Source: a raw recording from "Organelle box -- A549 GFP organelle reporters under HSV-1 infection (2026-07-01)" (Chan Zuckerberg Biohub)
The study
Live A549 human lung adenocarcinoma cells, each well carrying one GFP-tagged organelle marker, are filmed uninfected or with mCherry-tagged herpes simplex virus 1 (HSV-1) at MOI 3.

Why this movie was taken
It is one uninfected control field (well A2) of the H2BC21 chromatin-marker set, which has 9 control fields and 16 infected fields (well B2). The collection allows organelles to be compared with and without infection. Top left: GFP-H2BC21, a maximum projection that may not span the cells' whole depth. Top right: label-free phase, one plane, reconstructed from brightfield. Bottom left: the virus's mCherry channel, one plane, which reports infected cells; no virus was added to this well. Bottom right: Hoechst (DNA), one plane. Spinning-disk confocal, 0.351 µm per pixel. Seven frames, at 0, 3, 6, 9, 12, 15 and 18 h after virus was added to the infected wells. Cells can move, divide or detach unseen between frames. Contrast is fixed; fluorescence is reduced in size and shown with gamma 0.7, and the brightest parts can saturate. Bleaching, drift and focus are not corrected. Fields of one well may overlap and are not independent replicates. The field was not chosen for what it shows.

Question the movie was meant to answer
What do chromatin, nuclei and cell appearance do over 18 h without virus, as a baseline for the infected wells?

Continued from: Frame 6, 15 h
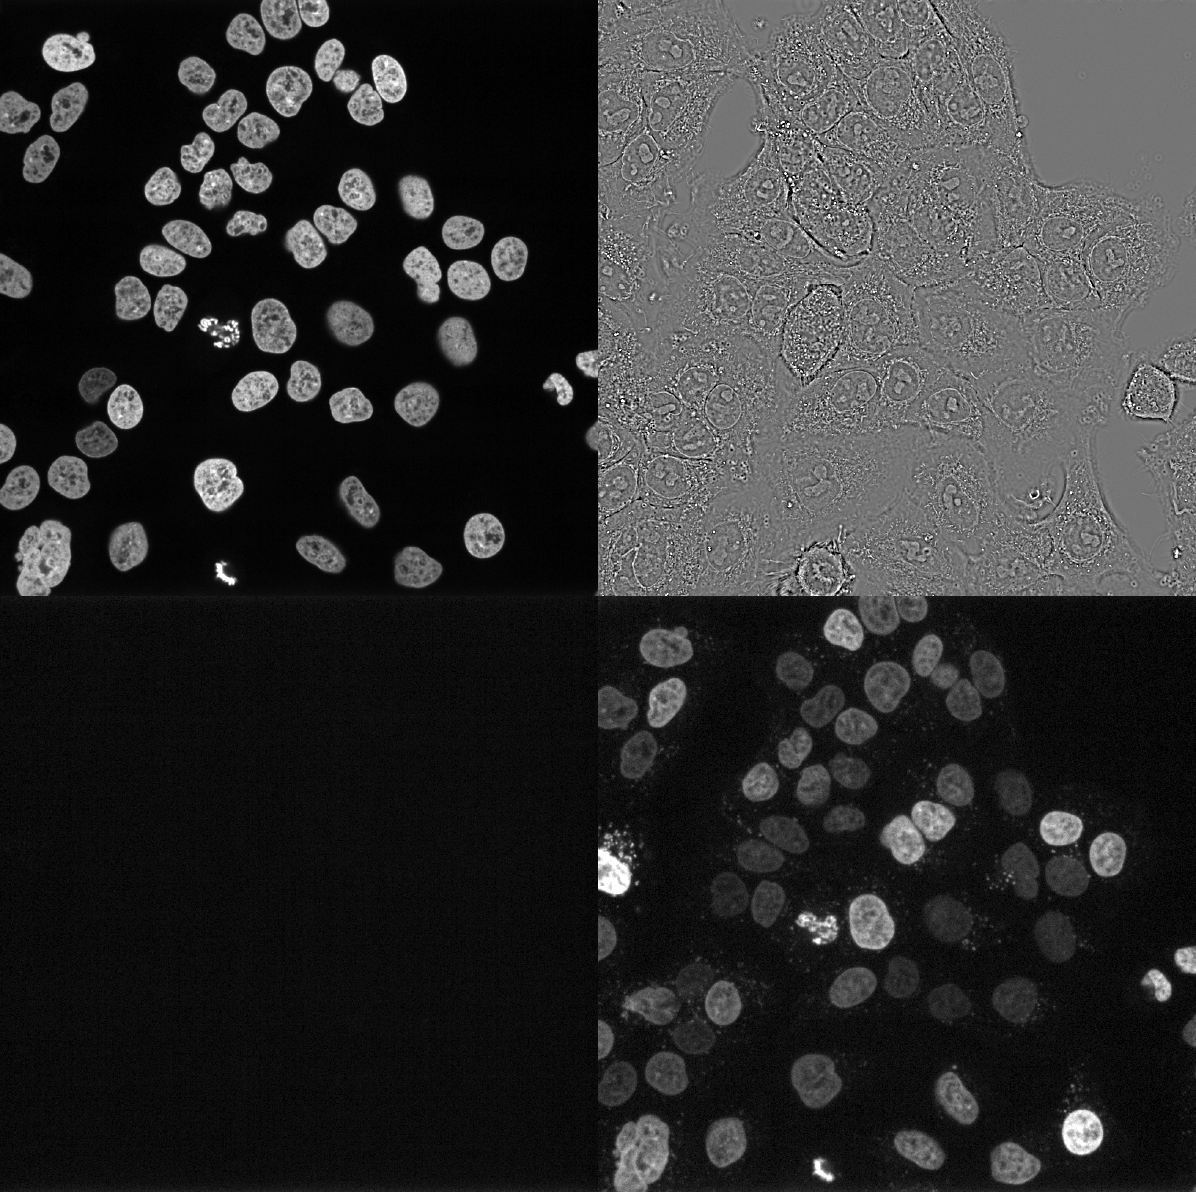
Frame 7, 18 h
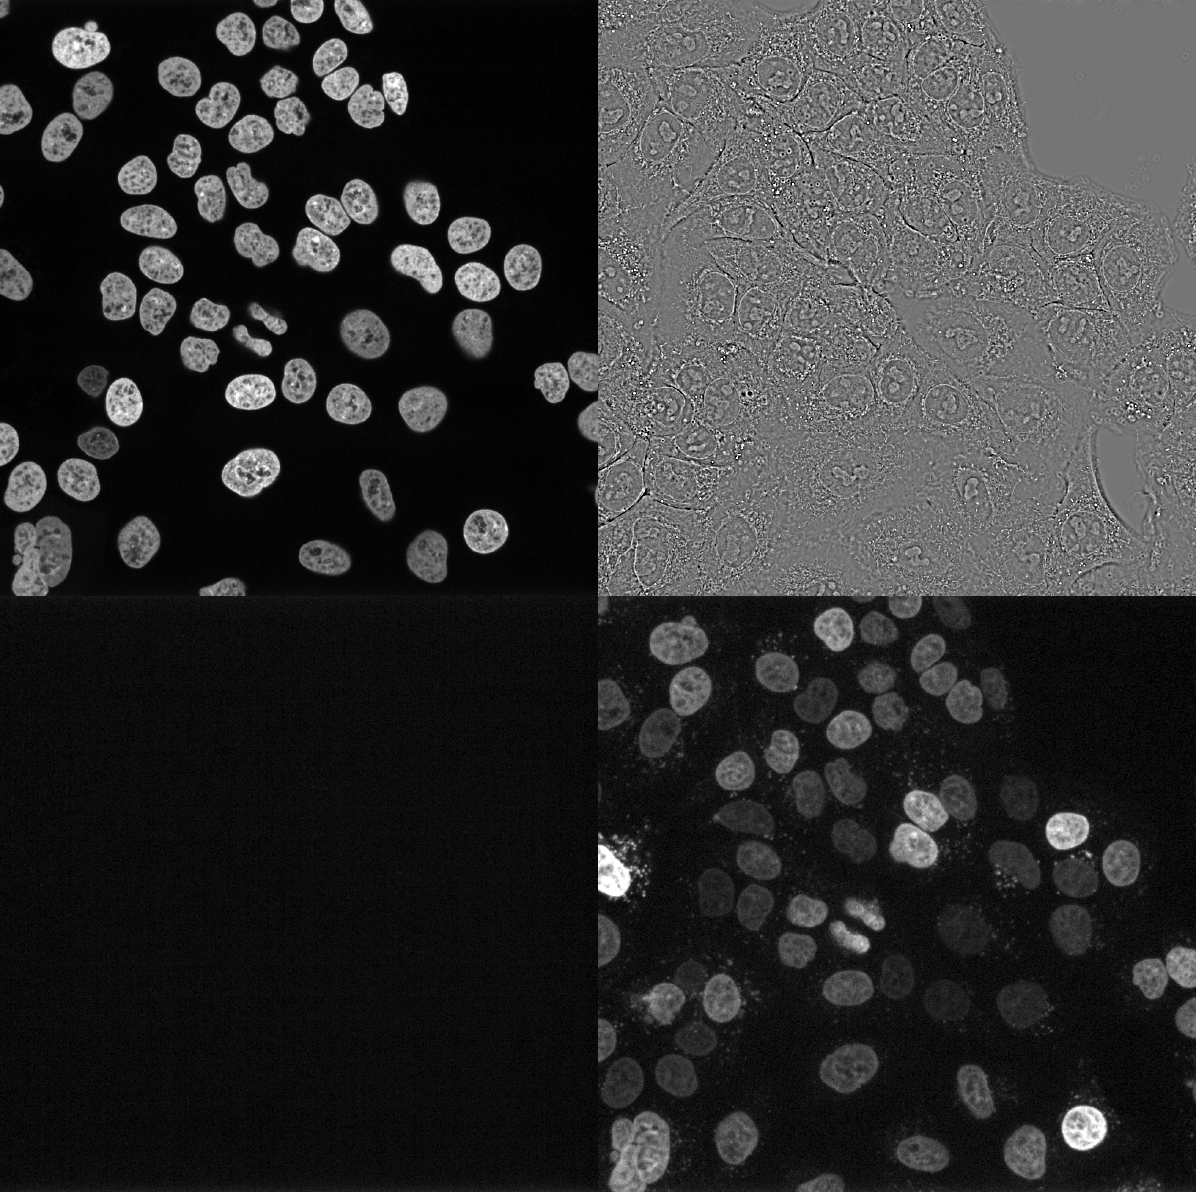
By 18 h all the mitotic cells seen at 15 h have probably finished dividing, and no condensed plate or rounded cell is visible, though mitosis could fall between samples. The prometaphase cell left of centre has been replaced by two interphase nuclei. Beside it, a large Hoechst-bright nucleus has given way to two slender, parallel nuclei that keep its strong Hoechst, probably fresh daughters still re-expanding. A large upper nucleus has apparently become a knobbly pair. At the bottom edge one daughter is probably visible, its sister out of field. The right-edge sisters have flattened and spread, helping bridge the gap to the island.

One interphase cell behaves differently. In the lower-left mass, the large right-hand nucleus has lost about half its H2B since 15 h while its Hoechst is nearly unchanged, and a faint GFP haze now fills the surrounding cytoplasm up to the cell border. Its smaller neighbour keeps its H2B, so these are probably separate nuclei. The envelope has probably leaked soluble H2B, but the haze holds only a small part of the loss, so histone breakdown or early death are alternatives.

The dumbbell nucleus has largely lost its waist, so that shape was reversible too. mCherry stays absent: the uninfected baseline is continued division, chromatin re-expansion and nuclear reshaping, with an occasional abnormal nucleus.

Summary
A549 cells package their DNA with GFP-H2BC21, so chromatin can be followed through the cell cycle. At 0 h the visible nuclei were in interphase, with meshwork chromatin and nucleolus-like holes. By 3 h two cells had condensed their chromosomes; by 6 h each had apparently become two flat interphase cells. Further divisions followed, caught from prometaphase to telophase at 9, 12 and 15 h, so the population cycles asynchronously. Some nuclei reached about twice the typical H2B before dividing, and the daughters shared it; one bilobed nucleus more than doubled its H2B from 6 to 15 h without visible division. Daughters rebuilt meshwork nuclei within one 3 h interval, then some enlarged and dimmed. By 18 h no mitotic figure was visible, and visible GFP nuclei had risen from about 40 to about 65, although cells crossing the field edges contribute. Cell cover rose from roughly two thirds to nine tenths of the field, joining the islands. Interphase nuclei also changed shape, some losing lobes or, in the dumbbell nucleus, a waist, without dividing. At 18 h one nucleus had lost half its H2B. The mCherry channel stayed dark throughout.

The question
This field answers partly. Without virus, interphase chromatin keeps its meshwork and holes, with no sustained push of chromatin to the nuclear edge. Condensation is brief and tied to mitosis (3, 9, 12 and 15 h), and re-expanded daughters follow (6 and 18 h). Cells stay mostly flat and cohesive, rounding to divide, and the layer becomes denser (0 against 18 h). A second control field of this well behaves alike, whereas in one infected field cells have retracted by 6 h and many nuclei by 12 h show a chromatin rim around an emptied interior, the marginalization known for HSV-1 (PMC5378911). Holes, lobes, rounding and brief brightening are therefore not evidence of infection on their own; a lasting rim is a better sign. The limits are few fields, 3 h sampling that leaves lineages inferred, and uncorrected focus and bleaching. Median nuclear Hoechst fell by about half while H2B fell far less, so Hoechst is a poor measure of DNA content here. Effects of Hoechst and illumination also cannot be separated from normal behaviour.

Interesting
1. Hoechst differs widely between cells with similar H2B and is not a stable family trait. Some probable sisters match (15 and 18 h), but the apparent daughters of the first mitosis differ fourfold by 15 h, and single nuclei lose half their level within 3 h. One very bright cell at lower right stays undivided throughout. Changing dye efflux, for instance by ABCG2, is a guess; single A549 cells can regenerate both dye-excluding and dye-retaining states (PMC5113006). The pattern is fairly sure, the cause uncertain. Test: inhibit ABCG2, and compare with DNA content in fixed cells.

2. A nucleus at upper left carries a small body containing H2B and Hoechst from 3 h, as it enters the field, to 18 h. It could be a stable bleb or an adjoining micronucleus. Its persistence is fairly sure, its identity uncertain. Test: z-stacks with lamin B1, and cGAS to detect rupture.

3. A large lower-left nucleus loses about half its H2B between 15 and 18 h with Hoechst nearly unchanged, while GFP haze appears in the cytoplasm. Interphase envelopes can rupture transiently elsewhere (PMC8657813), but the haze is too faint to hold all the lost H2B. The loss is fairly sure, the cause a guess. Test: faster imaging with an NLS reporter, cGAS and a death marker.

